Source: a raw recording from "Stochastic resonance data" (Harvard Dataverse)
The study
The authors patch-clamp single cells isolated from the rabbit sinoatrial node, the heart's pacemaker, inject sine-wave or noise currents of different amplitudes, and record voltage and calcium to test how the cells respond.

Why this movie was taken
It is one of forty calcium recordings, collected with different noise amplitudes; each movie's first 10 s are its own baseline. Some may be repeat trials on one cell. The cell is under perforated-patch current clamp, with no drug listed. Left: calcium indicator fluorescence (dye not recorded), grey, fixed contrast. Right: the same field as smoothed dF/F, black 0 to white 0.51, relative values only; movement or focus shifts also show here. White-noise current (listed amplitude 25 pA) is injected through the pipette at 10-20 s (frames 201-400), with none at 0-10 s or 20-30 s. 600 frames, 50 ms each, 0 to 30 s, each averaging 5 camera frames (100 frames/s, inferred), binned 3x3, and the deposit may be filtered in time. Voltage is not shown; pixel size is unknown. Other cells or debris may be in view; a straight horizontal step or fine grid is probably a camera artefact. Not chosen for its content, so it may be uneventful.

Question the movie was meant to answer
Does the cell's calcium signal change over time, and does its activity differ before, during and after the noise current?

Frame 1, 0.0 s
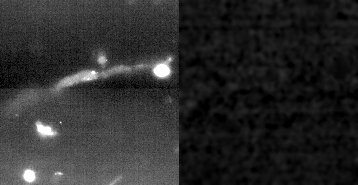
The sinoatrial node cell lies as a long, slender spindle, a typical shape for an isolated pacemaker myocyte, with a thicker middle that tapers toward a very bright round body. That body and the other saturated bodies are probably rounded, calcium-overloaded cells or debris. The blurred extension at the other end could be an out-of-focus part of the cell or the patch pipette.

In such cells, other work shows two coupled oscillators. Membrane currents, including the funny current and calcium currents, slowly depolarise the cell, while ryanodine receptors on the sarcoplasmic reticulum release local calcium that drives inward sodium-calcium exchange current. Together they reach threshold, L-type channels open, and store release raises calcium throughout the cell; SERCA and the exchanger then clear it. The noise current, due at 10 s, will test whether random voltage fluctuations can trigger, speed up or disrupt this cycle.

For now no current is injected, and the cell shows resting indicator fluorescence without a calcium rise: the dF/F map has no cell-shaped signal above background mottling. The small bright spots along its middle are probably dye-filled compartments or attached debris, since they have no matching dF/F signal. One frame cannot tell a quiescent cell from one caught between beats.

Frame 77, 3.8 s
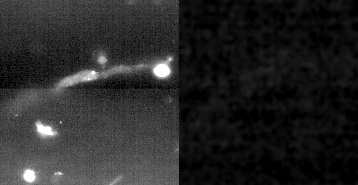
The pacemaker cell stays near its resting calcium level without injected current, and it fires no whole-cell transient from 0 to 3.8 s. The strongest hint of activity is a very faint dF/F band along the cell and its blurred extension from about 1.4 s. It is unlikely to be calcium: it ends in a single step at about 2.65 s, when nearby bodies that are not part of the cell dim too, so illumination or focus explains it better than a beat or store release.

The spindle keeps its shape, with no obvious contraction, though pacemaker cells have few myofilaments and shorten little.

Rabbit pacemaker cells often beat two or three times a second near body temperature, so a freely beating cell would have fired several times by now. This one is quiescent or has a very long interval between beats. A small voltage oscillation that stays below threshold would leave no calcium transient, so voltage would be needed to see whether the membrane clock is still running.

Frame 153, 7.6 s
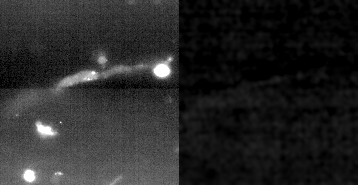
The pacemaker cell still shows no whole-cell calcium transient, and the current has not yet been switched on. The faint dF/F traces look more like slight sideways movement than calcium release: at about 4.5 s a weak band lies on the cell's upper flank, whereas at 6.4 s and now a thin line runs along its lower flank with a darker upper flank, and there is little rise across the cell body. Store release triggered by an action potential should lift calcium throughout the cytoplasm rather than alternate between opposite edges. The cell has drifted slightly toward its lower side over these seconds, which accounts for the pattern. A drop at about 6.65 s is shared with nearby bodies, so it is a change of illumination.

Bath flow or pipette drift could sway the cell; a tiny contraction is possible but unsupported by any shortening. No transient occurs anywhere in this interval, so the cell is silent as far as calcium can show, and is either dormant or waiting through a very long diastole.

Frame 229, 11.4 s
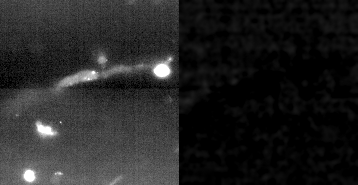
The noise current has now been on for about 1.4 s, and the pacemaker cell has not fired, but it has given one weak, brief calcium signal. At 10.55-10.6 s dF/F rises along the extension, the thick middle and the arm together, and it is nearly gone by 10.65-10.7 s. The rise is well under a tenth of a full-strength beat is likely to be, yet it stands clear of anything in the baseline, and neighbouring bodies do not brighten with it, so illumination does not explain it.

Because the whole length brightens within about 50 ms, a shared trigger is likelier than separate ryanodine receptor clusters firing by chance. A noise-driven depolarisation that opened a few L-type channels, with little store release, is one possibility; a spontaneous subthreshold oscillation is another. Pacemaker cells have high input resistance, so tens of picoamps can shift their voltage by millivolts or more, although membrane capacitance smooths out the fastest fluctuations.

By 11.4 s the cell is back near rest. A faint patch on the upper side of the extension, with a slightly dark lower flank, is roughly the reverse of the lower-flank line at 7.6 s and fits the cell swaying back.

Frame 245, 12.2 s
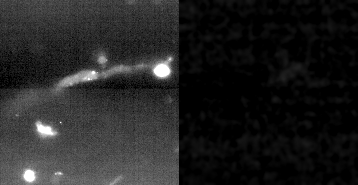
The pacemaker cell still gives no full whole-cell calcium transient about 2.2 s into the noise current, but its slender arm, between the thicker middle and the bright round body, is probably starting a weak local rise. A faint dF/F patch appears there at about 12.1 s and is broader and slightly stronger at 12.2 s, while the thicker middle stays dark. Before this the cell shows nothing sustained, and the patch on the blurred extension at 11.4 s is gone by 11.6 s, which weakens the idea of lasting release there.

If this is calcium, a cluster of ryanodine receptors may be releasing locally without recruiting the rest of the store. An action potential would normally raise calcium along the whole cell almost at once. The patch barely exceeds the background and spills past the arm toward the blurred body above it, but a position shift alone does not reproduce it. One such patch cannot be attributed to the noise.

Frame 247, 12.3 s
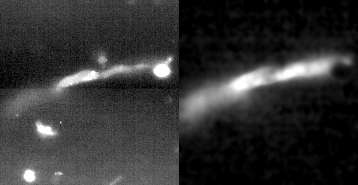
The pacemaker cell has fired its first clear whole-cell calcium transient, about 2.3 s into the noise current. Its dF/F jumps within one frame step from near background to near the top of the scale, along the thick middle, the slender arm and the blurred extension. So fast and widespread a rise, with no visible travelling front, fits an action potential opening L-type channels and triggering ryanodine receptors along the cell; a calcium wave would normally spread more slowly. The faint signal in the near part of the arm grew over the 100 ms before the upstroke, while the thick middle and the extension stayed near background. Local release there may therefore have added exchanger current that helped reach threshold, but its role is unproven.

The extension's response shows that it is probably out-of-focus cell, not pipette. The saturated round body cannot report a rise.

The cell's stores are evidently loaded. The noise may have pushed the membrane to threshold, but one transient could also be a slow spontaneous beat.

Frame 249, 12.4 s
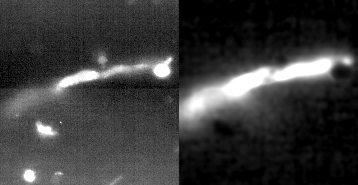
The pacemaker cell's calcium transient has peaked and is just starting to decline. The 12.3 s view was still the upstroke: over the next 50 ms dF/F climbed beyond the display ceiling along the thick middle and arm. The indicator image is not saturated in the arm, and there fluorescence peaks at about 12.35 s, roughly doubling, then slips a little by 12.4 s, as the extension does. The dip is therefore shared along the cell, and the darker notch between middle and arm need not mean faster clearance there. All parts brightened together, which still favours action-potential-triggered release over a slow wave, although possible filtering in time blurs the exact timing.

Release from ryanodine receptors is probably now waning while SERCA refills the store and sodium-calcium exchange expels calcium.

The small tip beyond the saturated round body also lights up, so the cell probably continues past it. No clear shortening accompanies the transient.

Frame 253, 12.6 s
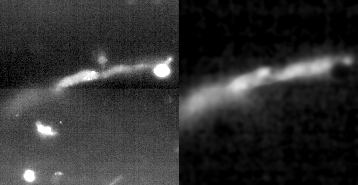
The pacemaker cell is now clearing its calcium transient, but in two phases. From 12.4 s to just before 12.6 s calcium falls only slightly: the thick middle and arm remain beyond the display ceiling while their clipped areas shrink, and the unclipped extension holds a near plateau. Within the last frame step, dF/F then drops along the whole cell, including the tip beyond the round body. The extension loses nearly two-fifths of its signal, so clipping alone does not create the abrupt fall.

This shared decline suggests clearance along the whole cell, and gives no reason to think the extension clears faster. SERCA and sodium-calcium exchange are probably outpacing a fading release; repolarisation could help by ending L-type entry and strengthening the exchanger, which would explain why a plateau of about 0.2 s ends so sharply. Filtering in time may sharpen or blur the step, and voltage would be needed to place repolarisation.

Calcium is still well above baseline, most clearly in the arm and at both ends of the thick middle. No second release is visible despite continuing noise.

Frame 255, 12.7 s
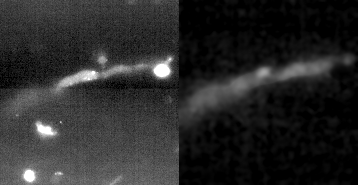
The pacemaker cell is still clearing its calcium transient, and the decline is already slowing. Over about 100 ms dF/F falls in two successive steps to roughly half along the arm, the extension-side end of the thick middle and the blurred extension alike. The drop just before 12.6 s therefore looks like the start of this fast decay rather than mainly a filtering step. SERCA and sodium-calcium exchange probably drive it together as release stops; the movie cannot separate them.

With the signal below the display ceiling, regional differences can now be compared. The cell is dimming almost evenly, except for a small spot at the arm-side end of the thick middle, which stays the brightest. It lies beside bright puncta in the raw image, so slow local clearance, calcium held in an organelle or a tiny displacement could each explain it. It is fading too, so renewed release is unlikely.

Calcium remains above baseline, and the continuing noise has not yet triggered another beat.

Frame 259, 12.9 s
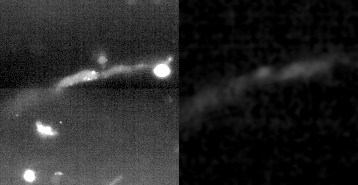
The pacemaker cell is nearing the end of its calcium transient and is still relaxing, with no second release. Over about 200 ms dF/F roughly halves again, a fall that took about 100 ms just before, so clearance is slowing. This is expected as calcium nears rest and SERCA and sodium-calcium exchange work on a smaller load.

The decline is no longer even: the extension-side part of the thick middle, the blurred extension and the far tip have all faded to a weak signal, about two-fifths of their 12.7 s level, while the arm keeps nearer three-fifths of its own. The arm's thinness should favour exchanger clearance, so weaker local SERCA, residual release or slight movement are all possible. The bright spot beside the puncta fades along with the cell, which makes long-lasting calcium trapping there less likely.

In pacemaker cells, exchanger current during this decay is inward and can support the next depolarisation. Here, despite continuing noise, it has not yet led to another visible beat.

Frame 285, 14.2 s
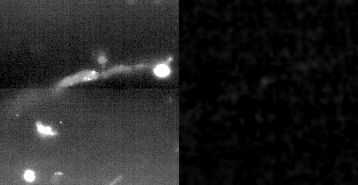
The pacemaker cell has finished its beat and is now producing brief local calcium releases that do not trigger another one. The thick middle is almost at background by 13.4 s, but the arm brightens again at 13.1 s and the middle's arm-side part at 13.2 s, favouring fresh release over slow clearance alone. From 13.6 s spots flash at different places, each lasting about 50-200 ms: at the extension-side end of the middle and near the middle-arm junction, then in the near part of the arm at about 13.75 and 13.9 s, with a dip between. At 14.0 s separate spots light the far arm, the near arm and the extension-side end of the middle together, above a weak cell-shaped band. By 14.2 s nearly all is gone.

Such scattered signals fit ryanodine receptor clusters firing as the store refills; they appear without matching dark edges, so sway does not produce them. In other pacemaker cells, local releases drive exchanger current that aids depolarisation (PMC5612473). Here they reach at most about a sixth of the beat in the arm, and are too weak or poorly synchronised to reach threshold despite continuing noise. Whether the noise promotes these releases, or the beat loaded the store and primed them, is unknown.

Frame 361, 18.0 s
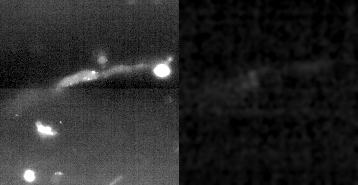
The pacemaker cell fires no second full beat from 14.2 to 18.0 s, but it is far from quiet: local calcium releases keep flashing along it while the noise continues, most densely until about 16.6 s and more sparsely afterwards. At 14.7 s several spots light the middle and arm at once, and over the next 100 ms the brightest moves outward along the arm, as if release were handed from one ryanodine receptor cluster to the next before dying out. At 15.55 s and again at 15.85-16.0 s weak rises cover the middle, the arm and the extension within a frame or two. A fainter one follows at 17.4 s. By 18.0 s the thick middle and far arm are slightly raised again.

These rises are about a tenth of the beat, and nearby bodies do not brighten with them, so they are probably calcium. Two kinds may be mixed: independent clusters firing in scattered spots, and near-synchronous rises that suggest a shared trigger, such as a depolarisation opening a few L-type channels. Neither drew enough exchanger or L-type current to reach threshold. The more diffuse band from 16.1 to 16.6 s owes something to movement or illumination, since it ends in a step that other bodies share.

The beat may have loaded the store, and the thinning of releases over these seconds would fit that load draining away.

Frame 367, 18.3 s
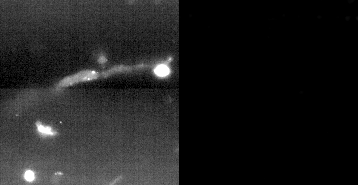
The pacemaker cell gives a brief local signal, probably a calcium release, but does not fire. The patch in the thick middle fades just after 18.0 s while a spot emerges at its arm-side end, beside the bright puncta. The spot is clearly above the flicker at 18.1 s, a faint smudge by 18.2 s, and does not spread as a wave. Its small size and lifetime of about 100 ms fit a cluster of ryanodine receptors opening and closing without recruiting its neighbours, so any exchanger current it produced was too little to trigger a beat. It sits beside puncta, but the brightness gained there is not matched by a loss next to it, so displaced puncta are a poorer explanation.

At 18.3 s dF/F falls to zero across the whole field, and the raw background and nearby bodies dim too. This is almost certainly a change in illumination or exposure, not the cell losing calcium, so weak signals cannot be judged here, but a full-strength transient should still show.

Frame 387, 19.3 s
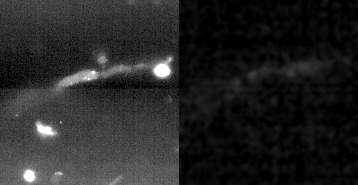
The pacemaker cell still does not fire a full beat late in the noise period, but it gives two weak, brief rises along most of its length. The dimming at 18.3 s has partly reversed and the cell is at background at 18.55 s. At 18.6-18.65 s the extension, the middle and the arm then rise together by roughly a tenth of the beat or less, and by 18.7 s only a line on the upper flank is left. Nearby bodies do not brighten, and no edge darkens in exchange, so a small calcium rise fits better than a position or focus shift.

At 19.0 s a small patch appears beside the bright puncta and fades by 19.2 s, close to the 18.1 s spot; this could be a repeatedly active release site. At 19.25-19.3 s a second weak rise covers the arm, the middle and the extension, strongest in the arm.

Such near-simultaneous rises are hard to build from ryanodine receptor clusters firing independently. A noise-driven depolarisation just short of threshold, opening some L-type channels and recruiting little store release, would produce them; a very small action potential is also possible, and only voltage could tell these apart.

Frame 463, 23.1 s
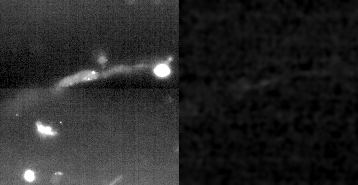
The pacemaker cell is now without injected current and does not fire. Just before the current ends, a compact spot flashes in the thick middle for one frame at 19.4 s, and a faint rise may follow at 19.8 s. The field is dim from about 19.5 to 20.1 s, as at 18.3 s, and the brightening at 20.3-20.6 s is shared with other bodies, so neither change can be read as calcium.

The clearest signal after the noise is a compact patch that fills much of the cell's width at the extension-side end of the thick middle. It builds from about 20.75 s, holds for most of a second and ends abruptly near 21.65 s, while the arm stays at background. It lies away from the puncta and has no dark partner, so local ryanodine receptor release is plausible, but it lasts far longer than the flashes seen during noise; repeated openings of one site or a local focus change could also sustain it. A single brief spot at 22.9 s in the middle is a better match to a local release. If either is calcium, such release does not need ongoing noise.

The thin lines along the lower flank at 22.5 and 23.1 s resemble those at 6.4 and 7.6 s and probably reflect sway. No brief cell-wide rise like those during noise can be separated from the field changes here.

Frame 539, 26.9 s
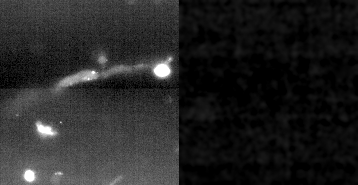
The pacemaker cell stays close to rest after the noise, with no full-strength calcium transient between 23.1 and 26.9 s. At 23.8 s a faint dF/F band follows the extension, the thick middle and the start of the arm. It could be weak distributed release, but it has a sharp lower border against a field that darkens at the same moment, so an illumination change or slight shift may explain it.

From 24.4 to 25.0 s a weak, slow patch lies near the middle-arm junction and the near arm. This is a possible local ryanodine receptor release, but barely above the flicker, and the surrounding field is dim for much of that time. From 25.7 s the middle and arm show no convincing rise. The middle even dips below its surroundings at 26.3 s, probably through movement or focus, and the diffuse patch near the extension at 26.9 s is too weak to count.

Local release, if present, is not recruiting the whole cell here. The cell is as silent as in the baseline, without the brief flashes and cell-wide rises that marked the noise period, so a dormant or very slow pacemaker is the best reading.

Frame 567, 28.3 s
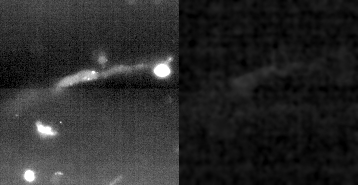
The pacemaker cell does not fire a full beat late in the recovery period, but one end of its thick middle brightens and stays bright. At about 27.0-27.2 s a compact dF/F patch appears at the extension-side end, much as at 21.2 s, and fluorescence there holds about a tenth above its earlier level through to 28.3 s, fluctuating with the field. The extension brightens slightly at first. At 28.3 s a faint band joins the bright end to the arm while other bodies in the field also brighten, so illumination contributes to that band.

A sustained rise over more than a second is unlike the brief flashes seen during noise, and does not suit ryanodine receptor clusters opening and closing in turn. Calcium held locally high, by leak from the store or weak clearance, is possible. However, the arm-side part of the middle darkens slightly meanwhile, the edge of the saturated round body brightens, and the site lies where the cell fades into its out-of-focus part. A slow drift or tilt bringing this end into focus is therefore at least as likely.

No full transient occurs, so whatever happens at this end is not enough to trigger one.

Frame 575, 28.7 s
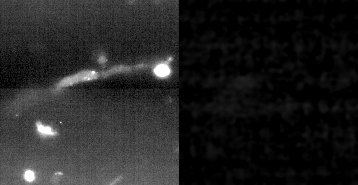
The pacemaker cell adds a small, brief rise on top of the brightened end of its thick middle and does not fire. The band already present at 28.3 s shifts toward the upper flank at 28.4 s, with a dark lower edge near the middle-arm junction, so sway contributes there. At 28.5 s it is strongest at the extension-side end of the middle. By 28.6-28.7 s the extra signal has gone, but that end settles back to the raised level it has held since about 27 s rather than to rest; the field-wide dimming at 28.7 s makes it look more nearly extinguished in dF/F than it is.

Ryanodine receptor clusters may have added some calcium over these few hundred milliseconds. Yet other bodies in the field brighten by a few per cent as the band does, and a slight shift and brightening of the whole image reproduce much of it, so movement and illumination could account for most of the change. The rise stays far below the 12.3 s transient and no front travels along the cell, so it is neither a beat nor a clear wave. If part of it is release, it occurs without injected current.

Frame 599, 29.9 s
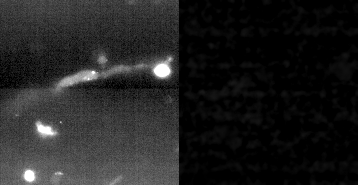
The pacemaker cell ends the recording without a second full-strength calcium transient. The extension-side end of its thick middle stays about a tenth brighter than before 27 s right up to the last frame, although dF/F fades there because its baseline follows slow changes. A steady rise that does not decay fits slow drift or focus better than ryanodine receptor clusters still releasing, though locally raised calcium is not excluded. The 29.3 s band runs along the lower flank near the puncta and continues as a straight streak past the cell while the field dims, favouring a shift or camera fluctuation. No brief flash or cell-wide rise is convincing here.

The only full beat came 2.3 s into the noise, with none in the 10 s before or the 10 s after. Weak rises along most of the cell's length were also clear only during the noise, and scattered local releases were most frequent in the four seconds after the beat. The noise may thus have carried a quiet or very slow cell close to threshold many times and across it once, without sustaining beating. One beat and no voltage record leave a spontaneous event possible, with the later releases following from the calcium it loaded.

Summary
A sinoatrial pacemaker cell normally couples membrane currents to store calcium release. An action potential opens L-type channels, ryanodine receptors release calcium along the cell, and SERCA and sodium-calcium exchange clear it. Here the cell fired no transient in the 10 s baseline, where the faint bands came from sway and illumination. Half a second into the noise, at 10.55-10.6 s, it gave a weak, brief rise along its whole length. At 12.3 s dF/F rose within one frame step along the middle, arm, out-of-focus extension and tip, with no travelling front, so an action potential probably triggered release. The signal peaked at about 12.35 s, held a near plateau, fell sharply from about 12.6 s, then slowed, and was almost at background in the middle by 13.4 s. No second full beat followed. Local releases flashed along the middle and arm, densely until about 16.6 s and sparsely afterwards, and weak cell-wide rises recurred, as at 14.0, 14.7, 15.55, 16.0, 18.6 and 19.3 s. After the noise these brief cell-wide signals stopped; what remained was mainly a patch at the extension-side end of the middle at about 20.75-21.65 s and a sustained brightening there from 27 s, which drift or focus may explain.

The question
Yes, with limits on cause. The cell's calcium clearly changes over time: the 12.3 s frame shows a whole-cell transient and the 12.9 s frame its decay, against quiet frames at 0.0 and 26.9 s. Activity also differs between periods. The one full beat fell during noise, with none at any time before or after, and weak rises spanning most of the cell were clear only during noise; the similar brightenings at 20.4 and 28.3-28.5 s were shared with other bodies in the field. The noise may have carried a quiet or slow cell to threshold once, and near it several times, without producing sustained beating. One beat cannot show cause: it came 2.3 s after onset and could be spontaneous, and many of the weak signals follow it, so they could reflect calcium it loaded rather than the current. The 10.6 s rise, which came before the beat, is not open to that objection. Voltage and repeat trials are needed.

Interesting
First, weak rises appeared almost at once along the middle, arm and extension at 10.55, 15.55, 18.6 and 19.3 s, each lasting about 100-150 ms and reaching roughly a tenth of the beat or less. Independent ryanodine receptor clusters should not light up together, so subthreshold depolarisations opening some L-type channels may drive them. Confidence is moderate that they are calcium, low for the cause. Simultaneous voltage, and repeats with an L-type blocker or ryanodine, would test it.

Second, calcium in the near arm crept up over about 100 ms before the beat (12.1-12.25 s), while the middle and extension stayed near background. Local release there could have added exchanger current that helped reach threshold. Confidence is low to moderate, because stronger local releases later led to no beat. Faster imaging with voltage, before and after ryanodine, would test it.

Third, local releases clustered in the four seconds after the beat, and at 14.7-14.8 s the brightest spot moved outward along the arm, as if release passed between neighbouring clusters. The beat may have loaded the store and primed them. Confidence is fairly high that the flashes are real, low for why they thinned out. Caffeine pulses at set times after a triggered beat, without noise, would separate store load from the effect of the current.

